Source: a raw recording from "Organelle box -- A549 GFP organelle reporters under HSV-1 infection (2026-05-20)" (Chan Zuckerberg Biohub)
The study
Live A549 human lung adenocarcinoma cells, each well carrying one GFP-tagged organelle marker, are left uninfected or infected with mCherry-tagged herpes simplex virus 1 (HSV-1) at MOI 3 and imaged on a spinning-disk confocal.

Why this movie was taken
It is one field of the uninfected control (well A5; 9 fields with this marker), for comparison with 16 infected fields in well B5. Fields of one well may overlap and are not independent replicates. Nobody chose it for what it shows, so it may be uneventful. Four panels show the same field: top left, GFP-tagged RPL36, a ribosome marker (maximum projection, which may not span the cells' whole depth); top right, label-free phase reconstructed from brightfield, one plane; bottom left, the virus's mCherry channel, one plane (no virus was added here); bottom right, Hoechst (DNA), one plane. There are 8 frames, 3 h apart, at 0 to 21 h after virus was added to the infected wells; cells can move, divide or detach unseen between frames. Scale 0.349 µm per pixel. Fluorescence is shown with fixed contrast and gamma 0.7, and the brightest parts can saturate. Bleaching, drift and focus were not corrected.

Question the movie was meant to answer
Without virus, what happens to the cells, their nuclei and the RPL36 signal over 21 h, if anything?

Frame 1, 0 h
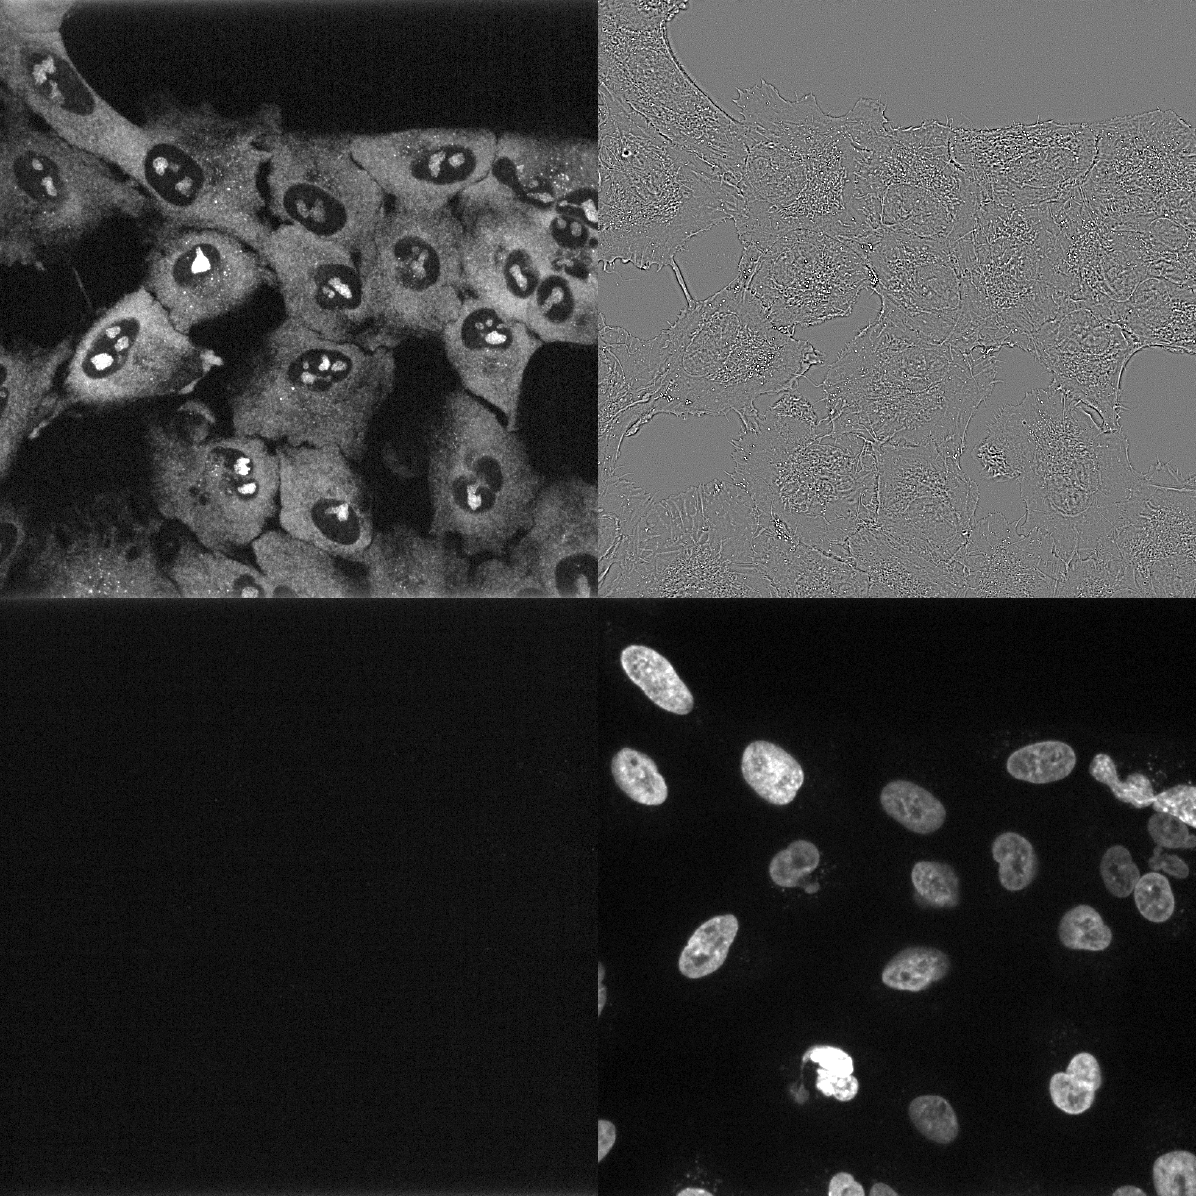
These A549 lung carcinoma cells carry GFP on RPL36, a protein of the large ribosomal subunit. Ribosomal proteins are made in the cytoplasm, imported into the nucleus and assembled with rRNA in nucleoli, and the new subunits are then exported to translate mRNA. RPL36 therefore reports two pools: nucleoli, where subunits are built, and cytoplasm, where ribosomes work. HSV-1 is known to remodel nuclei and nucleoli and to suppress host protein synthesis, so this uninfected well tests what cells do without it.

At the start, ribosome production appears to be in place: most nuclei hold one to several bright nucleoli in a dark nucleoplasm, matching Hoechst-poor holes, while RPL36 fills the cytoplasm. Its level varies between cells, probably through differences in expression and thickness. The cells are spread and flat in a patchy sheet, with ruffled free edges and open space to move into. No cell is clearly in mitosis, and the mCherry channel is dark, as expected.

The nuclei are not uniform. Most are smooth ovals, but some are lobed, one is twisted beside a cluster of small nuclei, and one is clumped and intensely Hoechst-bright. That last cell is still spread, with bright RPL36 bodies, so abnormal chromatin or early death are both possible.

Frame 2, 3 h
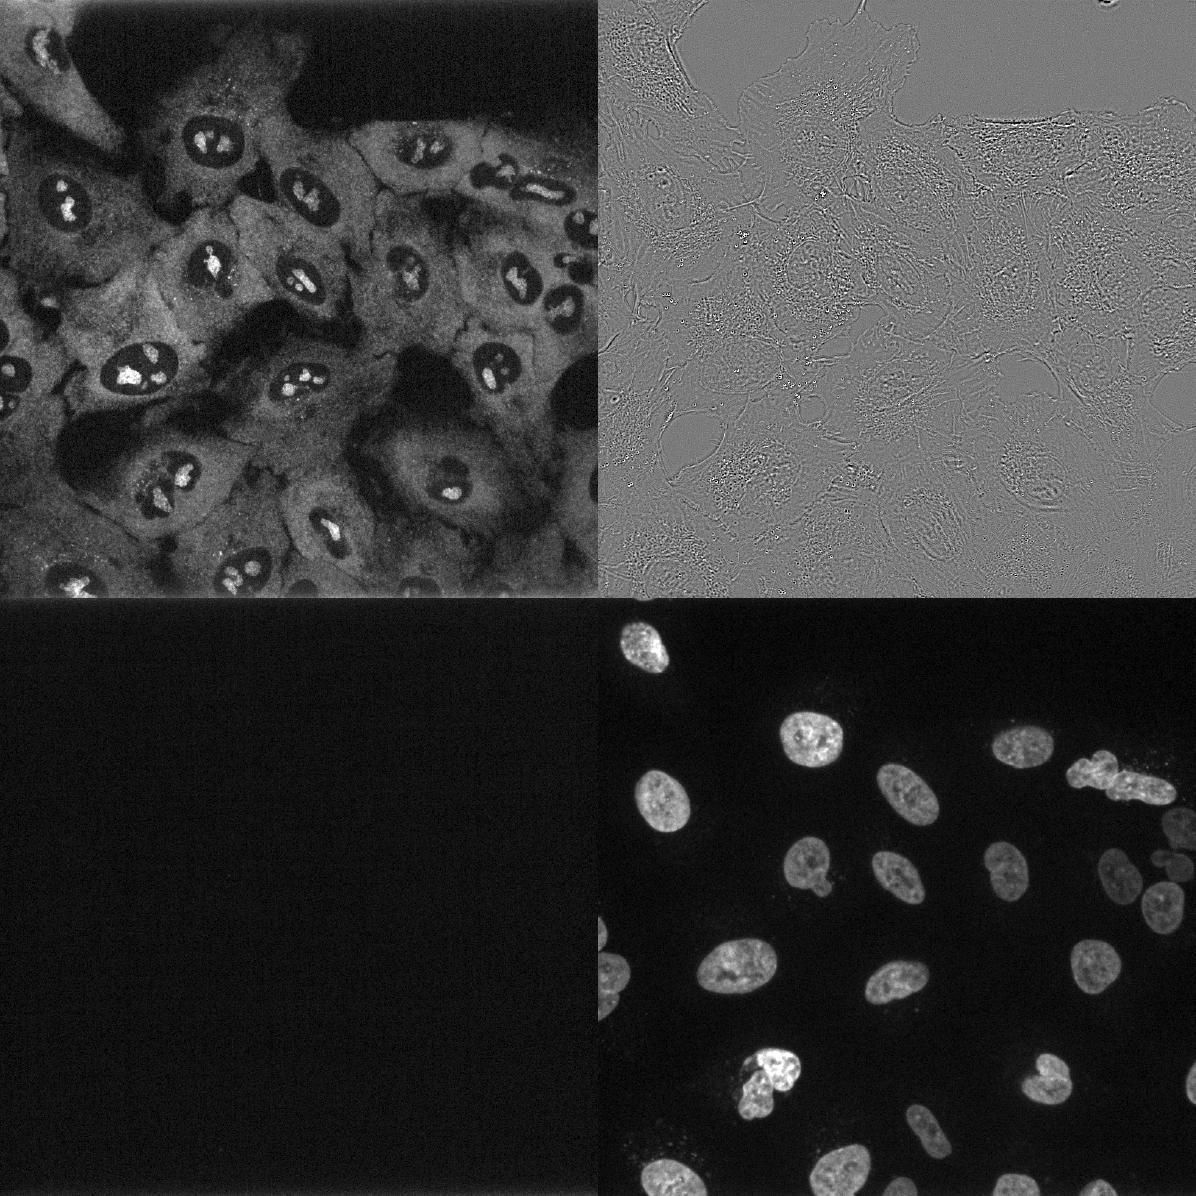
The uninfected cells are spreading and crawling into free space, while ribosome production appears to carry on. A cell at the free margin has pushed a broad, thin lamella outward, probably by actin-driven protrusion, and its nucleus has followed. Neighbours have flattened into several of the gaps, although openings remain. Cytoplasmic RPL36 looks dimmer in several of these cells. Thinning as they spread could explain that without any loss of ribosomes, though bleaching may contribute. Nucleoli remain bright and compact within dark nucleoplasm, so there is no sign of nucleolar dispersal.

The clumped, Hoechst-bright nucleus now argues against early death: it has opened into dimmer lobes with visible chromatin texture, and its cell is spread with intact nucleoli. Nuclear unfolding as the cell flattened is one explanation, recovery from abnormal condensation another. Other irregular nuclei persist, including one with a small bud, so odd nuclear shape is part of this population's baseline without virus. No mitotic figure is visible, and mCherry stays dark.

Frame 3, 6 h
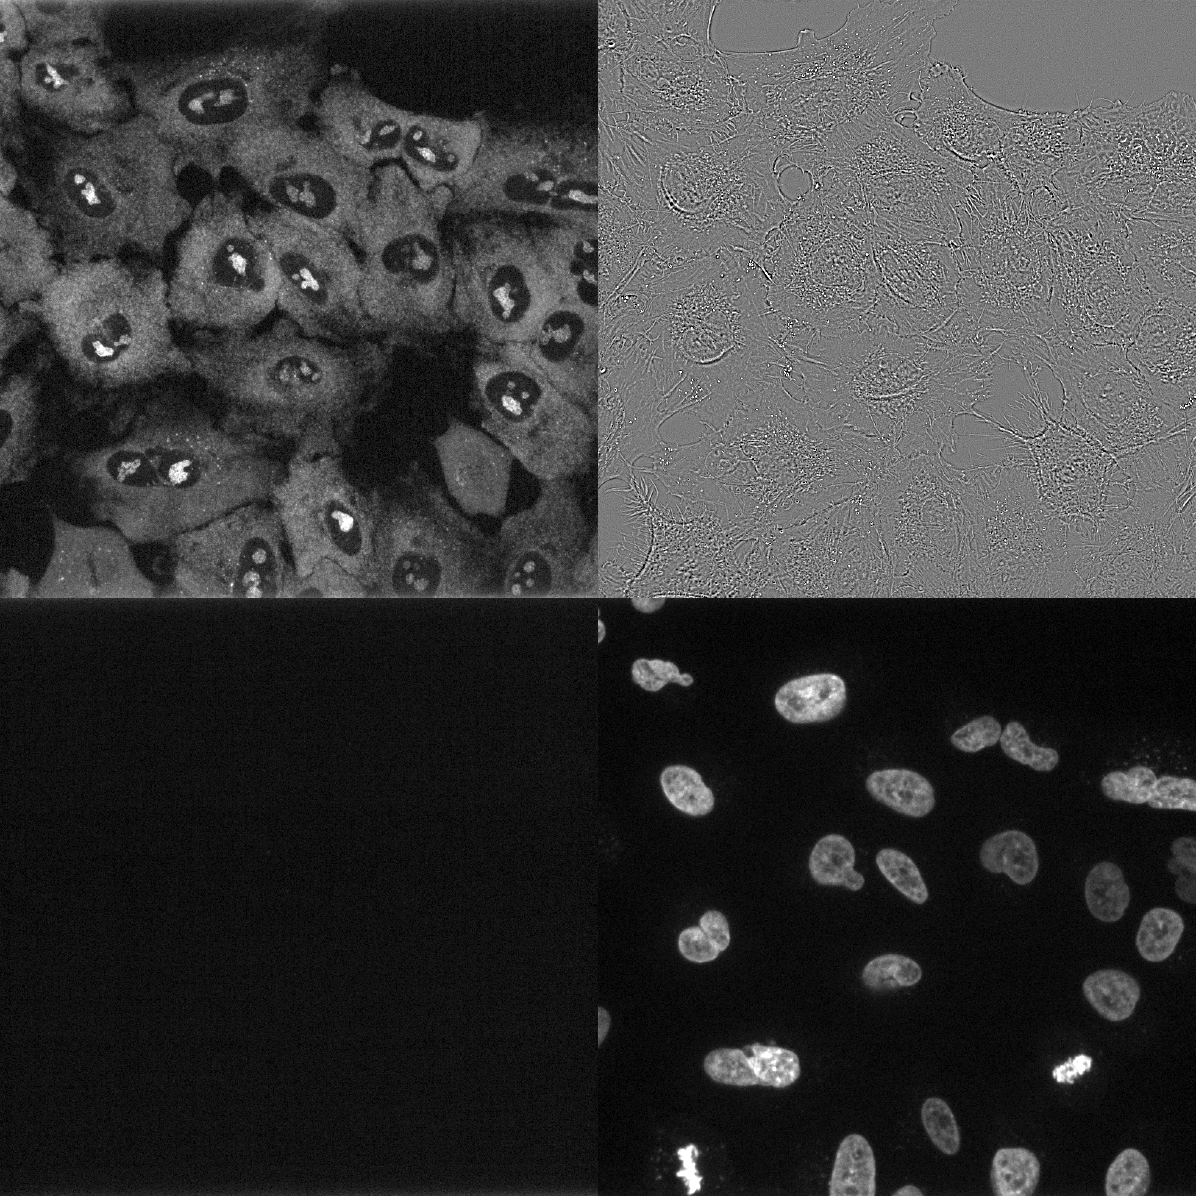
The uninfected cells are still cycling: two have entered mitosis since 3 h. Their chromosomes form compact, intensely Hoechst-bright, plate-like masses, consistent with late prometaphase or metaphase. In both, the nucleoli and the dark nucleoplasm are gone and RPL36 is nearly even through the cell. Mitosis is known to shut off rRNA transcription, dismantle nucleoli and open the nuclear envelope, so ribosomal proteins and subunits can mix. One mitotic cell has drawn in its margins, leaving fine retraction fibres, and appears to be the cell whose nucleus was deeply cleft at 3 h. An irregular nucleus therefore need not stop a cell from entering division.

At the free margin, two smaller adjacent nuclei with nucleoli sit where one nucleus was, probably daughters of an unseen division, though a neighbour could have moved in. The leading cell has advanced further. Interphase nucleoli remain bright and mCherry dark, so this nucleolar loss is confined to the dividing cells and occurs without virus.

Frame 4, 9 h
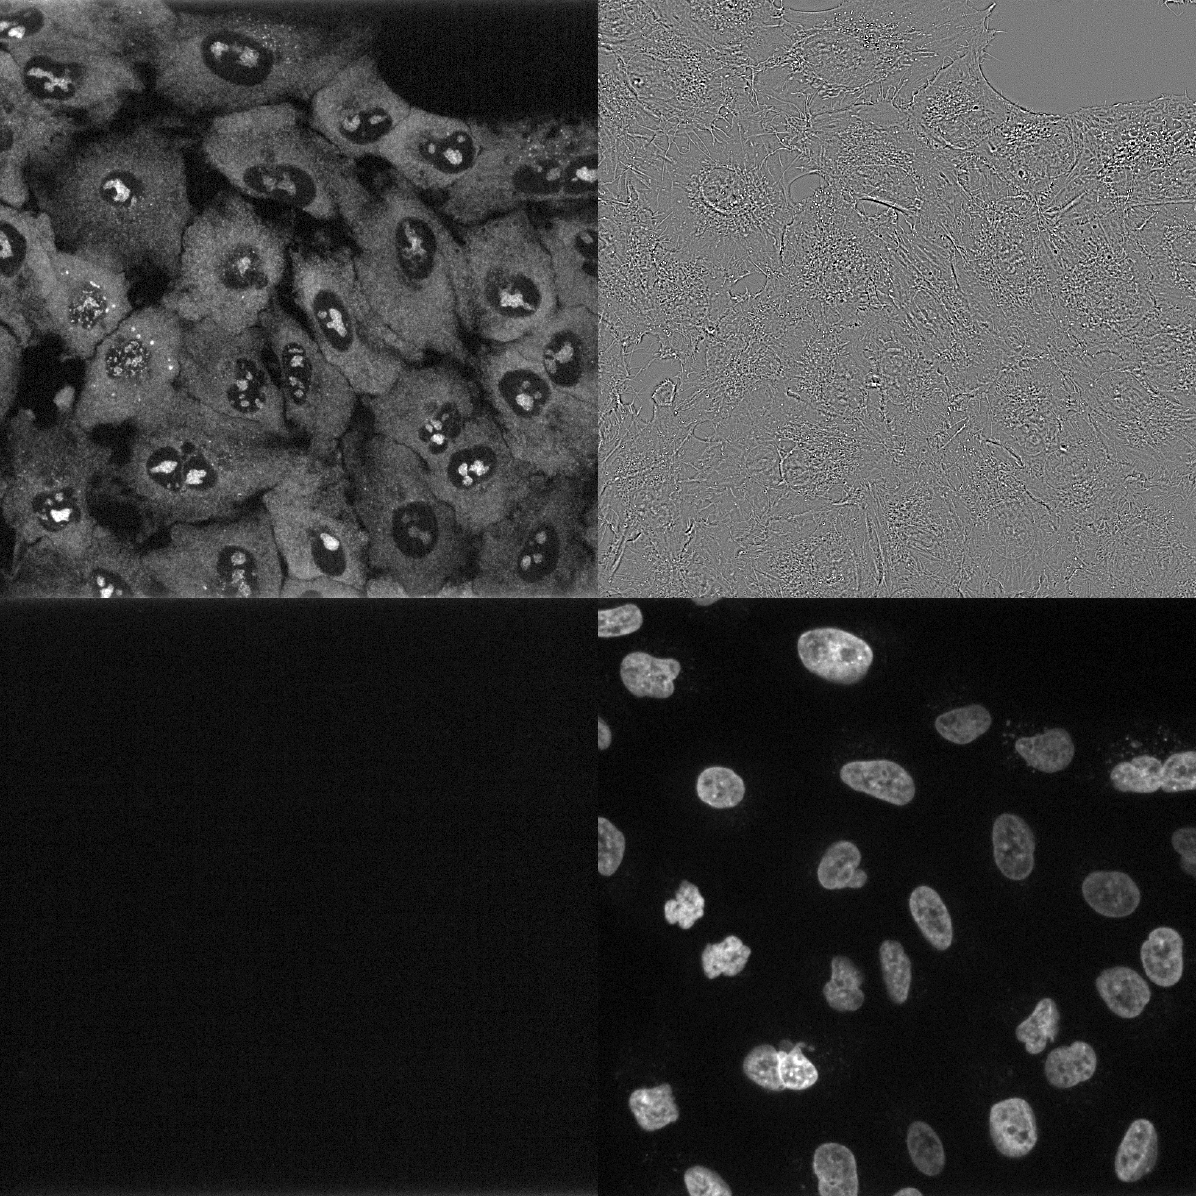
Both cells caught in mitosis at 6 h have finished dividing. Where each chromosome plate stood there are now two nuclei, and their RPL36 is back in bright nucleoli within dark nucleoplasm. Envelope sealing, nuclear import and nucleolar rebuilding therefore took less than 3 h, and the spreading daughters fill the gaps around them.

A third cell, with a bilobed nucleus at 6 h, has been replaced by an adjacent pair at an earlier stage. Their nuclei are small, crinkled and Hoechst-bright, with RPL36 in many small foci rather than a few bodies, and the nucleoplasm is not yet cleared. They are probably in late telophase or early G1: in other cells, nucleolar components first gather in prenucleolar bodies, then coalesce. Their cytoplasmic puncta may be leftover nucleolar material. A fourth pair probably came from another unseen division.

Several daughters are lobed, so post-mitotic reassembly is one likely source of the irregular nuclei. mCherry stays dark.

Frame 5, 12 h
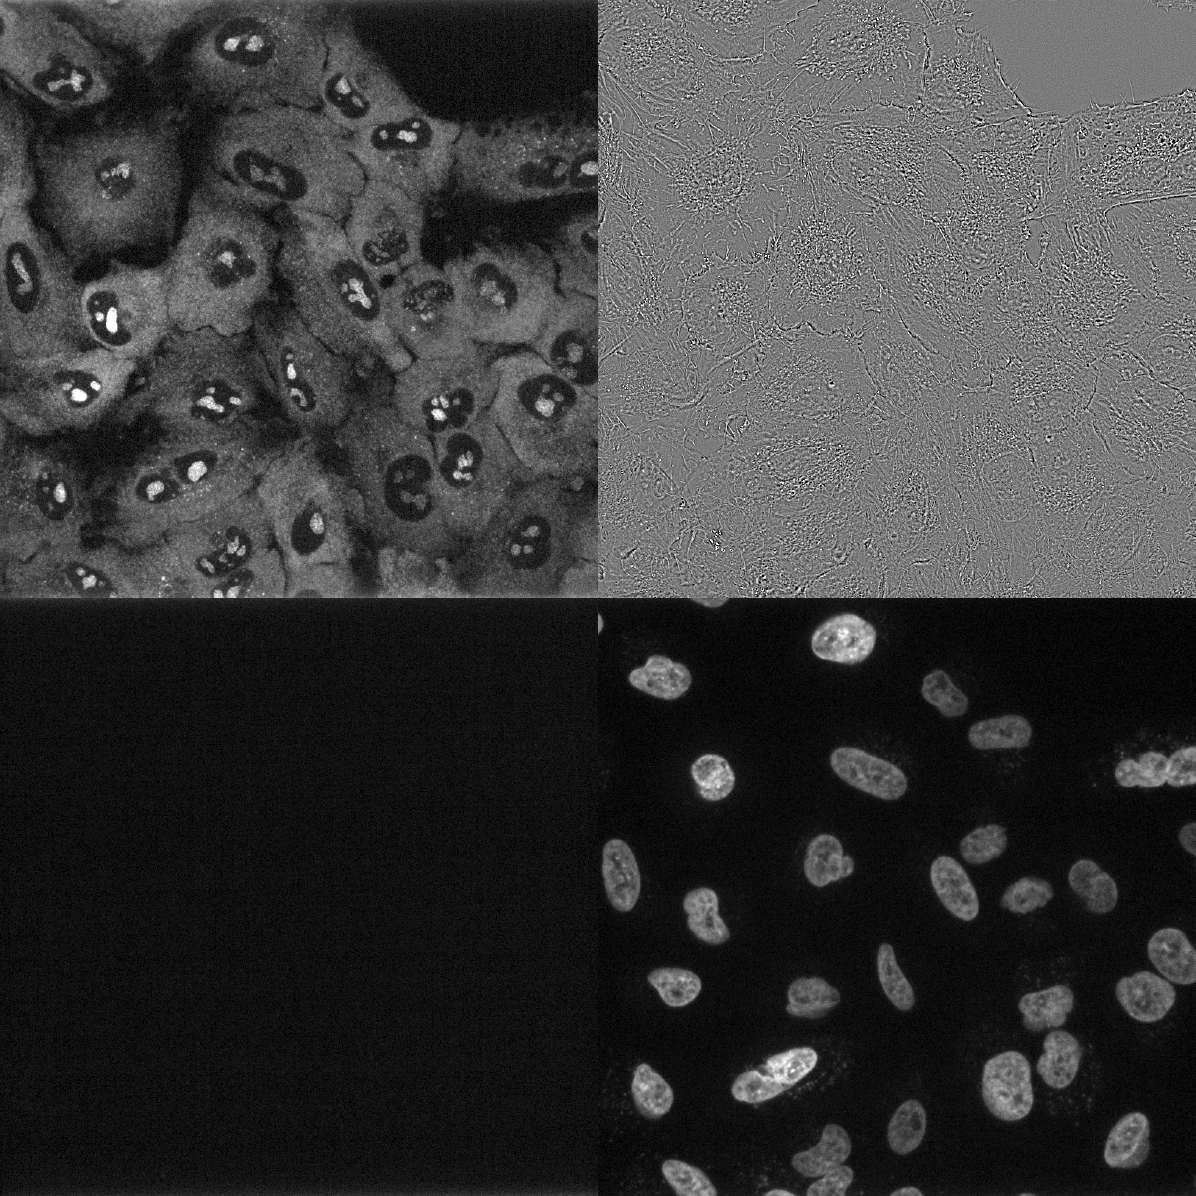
The daughters caught rebuilding their nuclei at 9 h have finished. RPL36 has gone from many small foci to a few large, bright nucleoli in cleared nucleoplasm, the cytoplasmic puncta are no longer evident, and the chromatin has relaxed from crinkled to smoother, still indented nuclei. This supports early G1 nucleolar assembly by coalescence, completed within 3 h. The two nuclei have moved slightly apart, while their cells stay compact and bright.

Division continues. Near the middle of the sheet, one oval nucleus has been replaced by two small ones whose RPL36 is still fragmented and poorly separated from the nucleoplasm. They are probably newer daughters at that same stage, though mitosis itself was missed.

Another cell may be preparing to divide. Its nucleus has shrunk from about 230 µm² at 6 h to 190 µm² and become infolded, its cytoplasm has gathered around it above a thin, dim periphery, and its nucleoli have lost about a third of their RPL36 signal since 9 h. Rounding up in late G2 or prophase fits this best; stress or a focus change could also contribute. The nucleus that was clumped and Hoechst-bright at 0 h is now two touching nuclei or lobes in one cell, each with a nucleolus, which looks like a stable binucleate or lobed state. mCherry stays dark.

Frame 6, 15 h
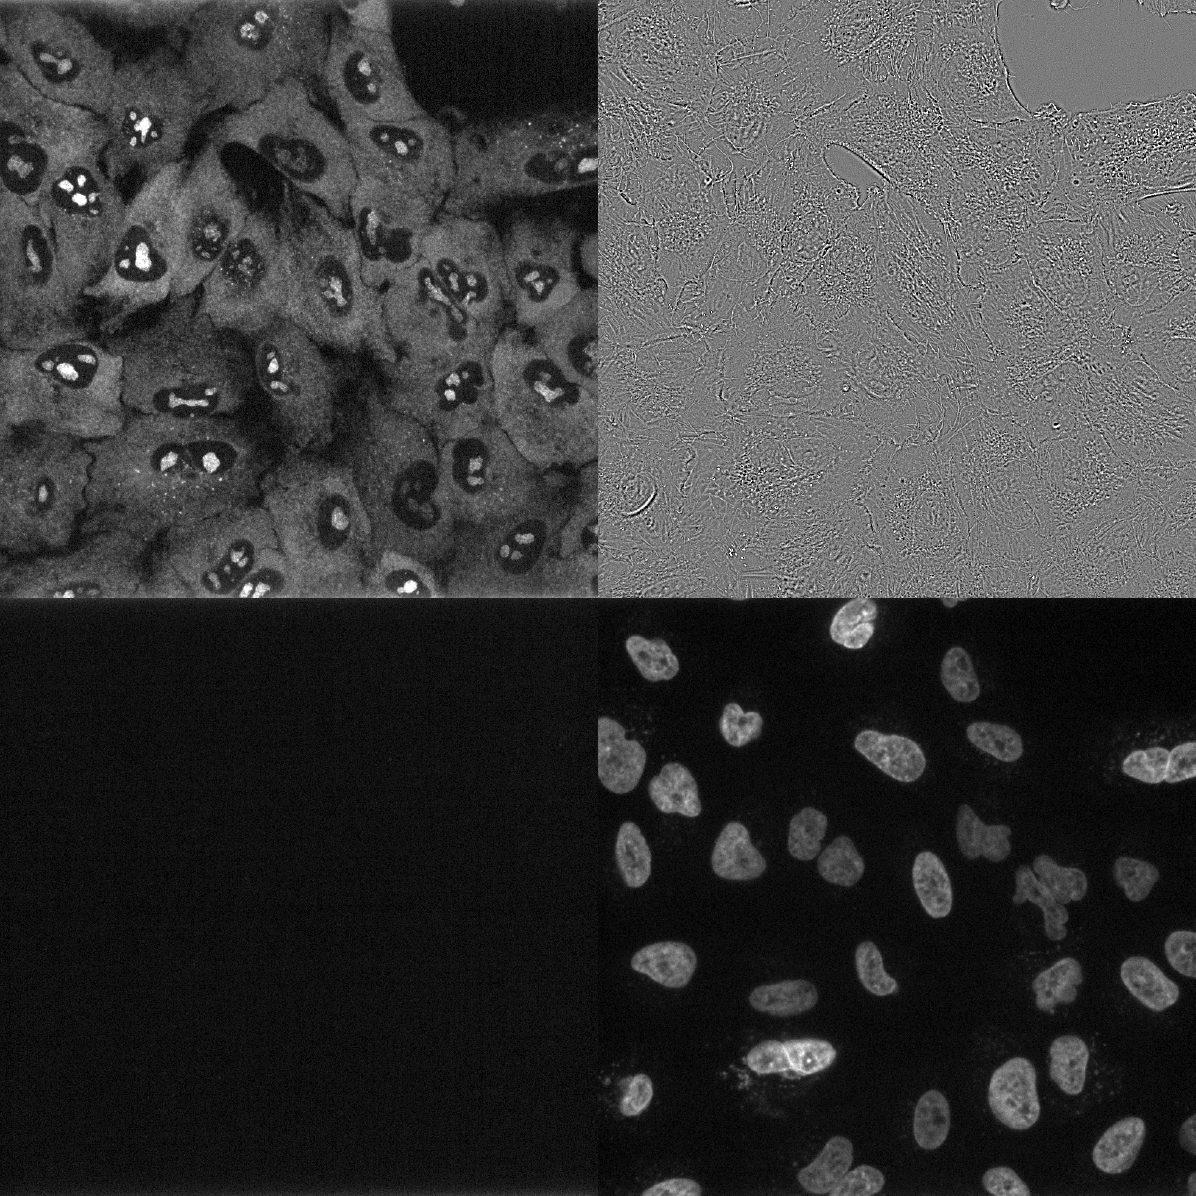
The uninfected population keeps dividing and rebuilding nucleoli. The cell with a budded nucleus in the middle of the sheet has been replaced by two adjacent nuclei with RPL36 in small, fragmented foci, so it probably divided and its daughters are in early G1. The likely daughters seen at 12 h are now further along, with larger RPL36 bodies in cleared nucleoplasm. Two deeply lobed nuclei lie close together there. One is probably a daughter, while the other may be the neighbour already cleft at 12 h, now moved closer, or the product of another unseen division; cell movement makes their lineage uncertain.

The cell that had gathered around a shrinking nucleus probably divided too. In its place lie two indented nuclei, each with several equally bright nucleoli in dark nucleoplasm, as in the early-G1 daughters seen at 12 h. This favours pre-mitotic rounding over stress as the reason for its earlier loss of contrast, although migration of one of the two cells cannot be excluded.

Cells have closed one opening, while a smooth-edged bare gap has appeared elsewhere, probably as neighbours pulled apart. The binucleate or lobed cell persists with its two halves pressed together. mCherry stays dark.

